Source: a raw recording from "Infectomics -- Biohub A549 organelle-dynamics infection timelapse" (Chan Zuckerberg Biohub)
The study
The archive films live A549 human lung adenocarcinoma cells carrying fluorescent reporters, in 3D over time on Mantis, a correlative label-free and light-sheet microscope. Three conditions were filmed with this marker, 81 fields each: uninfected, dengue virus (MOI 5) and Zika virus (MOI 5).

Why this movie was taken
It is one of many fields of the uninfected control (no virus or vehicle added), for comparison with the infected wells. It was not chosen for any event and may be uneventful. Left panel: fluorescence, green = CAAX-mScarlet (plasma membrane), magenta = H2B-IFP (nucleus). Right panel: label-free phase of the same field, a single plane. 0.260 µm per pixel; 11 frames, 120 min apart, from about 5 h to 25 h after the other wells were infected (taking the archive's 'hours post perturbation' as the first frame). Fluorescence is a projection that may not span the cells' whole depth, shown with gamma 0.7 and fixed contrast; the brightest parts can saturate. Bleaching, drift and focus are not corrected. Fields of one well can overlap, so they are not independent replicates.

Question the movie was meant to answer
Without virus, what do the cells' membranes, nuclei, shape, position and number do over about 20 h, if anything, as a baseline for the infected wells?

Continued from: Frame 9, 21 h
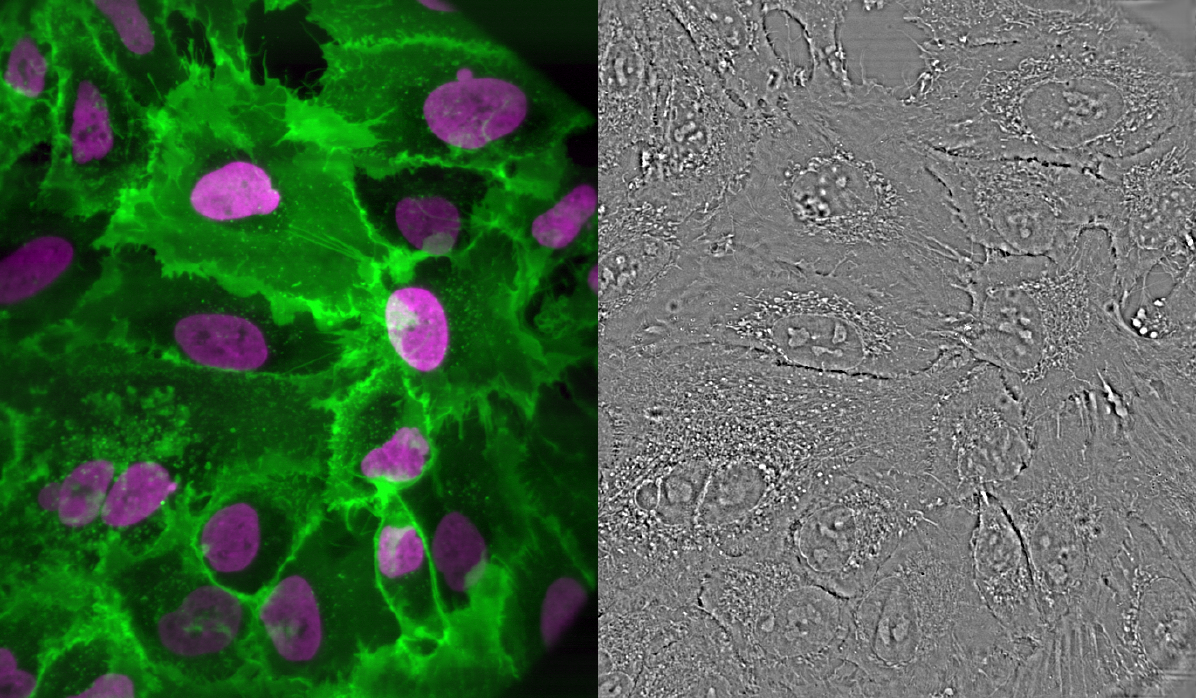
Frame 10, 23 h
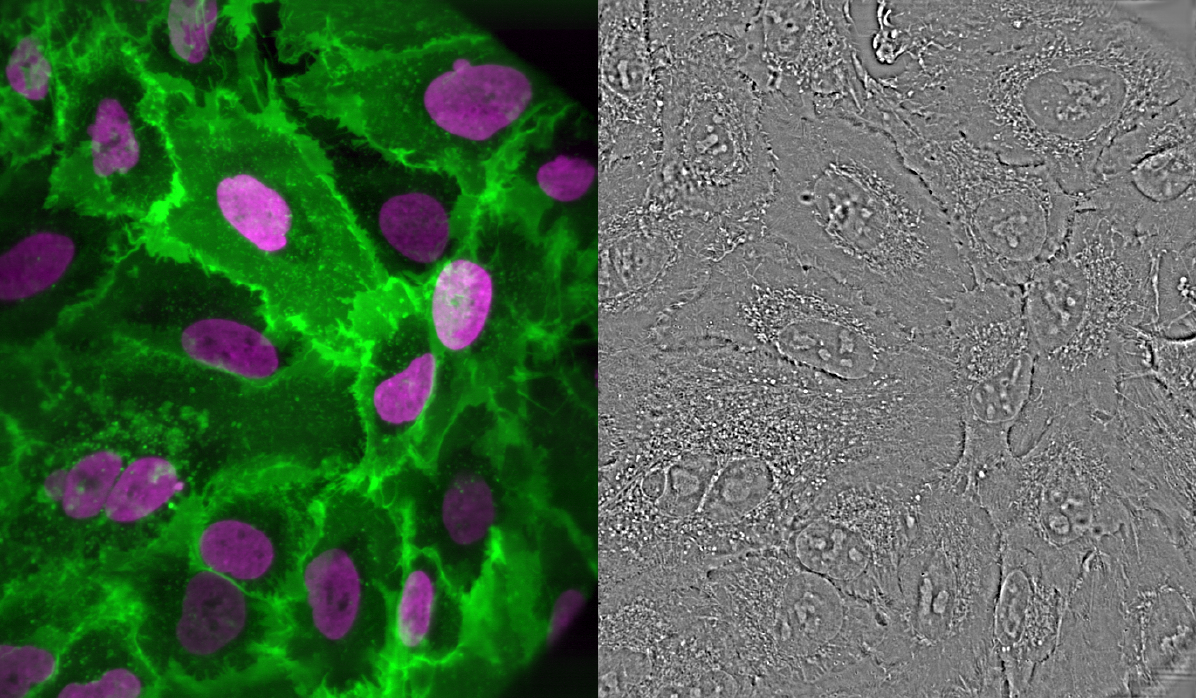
The two probable daughters have parted, which strengthens the division reading. Their nuclei are now about 56 µm apart instead of 24, and the intense CAAX knot between them is gone, so the bridge has probably been cut and its membrane resorbed, although abscission itself was not seen. The upper nucleus has lost its lobes and become a smooth teardrop along a neighbour's border, fitting early G1 re-expansion. The lower sits narrow and elongated in a slim cell, probably shaped by crowding. A lower neighbour's nucleus has moved about 11 µm toward the space they left.

The upper cell is becoming more polygonal: its broad ruffled front has shrunk, its right border has straightened and its nucleus has turned, the small lobe still attached. The dim nucleus is no longer overlain by bright CAAX, so that overlap was temporary. The bright oval nucleus has shifted another 13 µm or so, and the upper gap has narrowed. The budded and multinucleate cells persist, and no mitotic chromosomes are visible.

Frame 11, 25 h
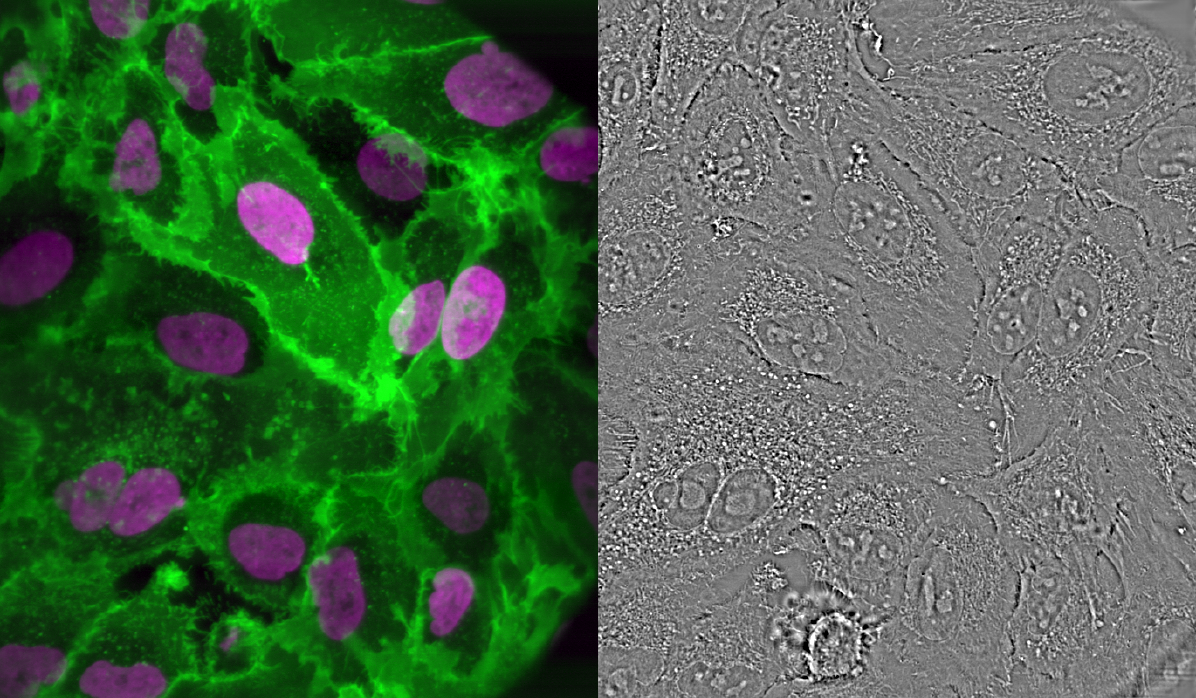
A lower cell has abruptly rounded, and its fate is open between mitosis and death. Its broad, dim interphase nucleus is gone. In its place phase shows a compact, refractile body with granules to one side, and bare gaps have opened around it. CAAX still outlines the cell, with short fibres reaching back over the bare surface like the retraction fibres of a cell that has just pulled in. The only H2B is a small rod about 7 by 3 µm, which could be the part of a chromosome plate that reaches the projection or a shrunken remnant. An earlier cell here rounded with almost no visible H2B at 7 to 9 h and probably respread, so missing chromatin is weak evidence of death. The granules could be apoptotic blebs, and only later frames could decide.

The daughters keep separating, to about 73 µm. The upper one's nucleus has moved some 19 µm to lie beside the bright oval nucleus, leaving CAAX fibres behind, probably retraction fibres; the lower nucleus has become broader. CAAX now overlies part of the upper daughter's nucleus, and again the dim upper nucleus, so lamellar overlap recurs. The multinucleate cell, its micronucleus and the other cell's nuclear bud all persist.

Without virus, this field's baseline is therefore continual crawling, gap closure, stable nuclear defects, two probable divisions and occasional rounding.

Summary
A549 cells migrate by pushing out actin-driven lamellae and retracting their rears, which remodels the sheet even without virus. At 5 h, CAAX marked ruffled, well-spread cells separated by open gaps. At 7–9 h contacts parted and gaps changed place, with CAAX strands left across them, while the total bare area stayed near a quarter of the field. From 11 to 17 h the cells respread and moved in until only a few percent was bare, but neighbours kept changing places and their edges repeatedly overlapped. One narrow cell probably squeezed through its neighbours at 13–19 h, although its path is inferred between frames.

Two cells probably divided. Between 7 and 9 h a dim nucleus gave way to two small ones in compact cells, which parted and grew by 11 h. Between 19 and 21 h an H2B-bright nucleus gave way to two smaller ones joined through a CAAX knot, separated by 23–25 h. Neither mitosis was caught. One cell rounded with almost no visible H2B at 7–9 h and had probably respread by 11 h. Another rounded at 25 h, entering mitosis or dying. The multinucleate cell with its micronucleus and the other cell's nuclear bud lasted throughout.

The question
This movie answers the question partly. Over 20 h, membranes continually ruffled and retracted, cell shapes became more closely packed, and nuclei moved, turned and deformed, mostly without losing integrity (5, 11, 15 and 21 h). Visible cells rose from roughly 15 to 21. Two probable divisions (9 and 21 h) add two, so entry from outside, possibly with drift, explains most of the rise; unseen divisions could contribute. No death is established. Rounding, loss of H2B from view and abnormal nuclei therefore cannot alone be called viral effects. Two-hour gaps, incomplete projection depth and one field prevent reliable division, death or speed rates, and no infected well is compared here.

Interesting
1. The multinucleate cell accumulates small phase-visible granules, about twice as dense at 21–25 h as at 5 h, and never divides. They could be lysosomes, lipid droplets or lamellar bodies, perhaps in a senescent cell. Phase texture rises across the whole field too, though less, so focus may contribute; their identity is a guess. LysoTracker, a lipid dye, and p21 or β-galactosidase staining would test this.

2. Two divisions are few for about 15 cells of a line that can double in about 22 h (PMC1368995). Crowding, light exposure or damaged nuclei could slow the cycle, but movement across the field border may hide daughters, and rounded cells can lose their chromatin from the projection. My confidence is low. FUCCI, shorter intervals, full-depth stacks, wider fields and unilluminated controls would test it.

3. CAAX edges repeatedly cross neighbouring nuclei, then withdraw (15, 21 and 25 h). Cells may migrate over or under one another through weak junctions. Overlap is likely; weak adhesion is speculative. Full-depth stacks with mixed membrane labels, plus E-cadherin staining and perturbation, would distinguish these.

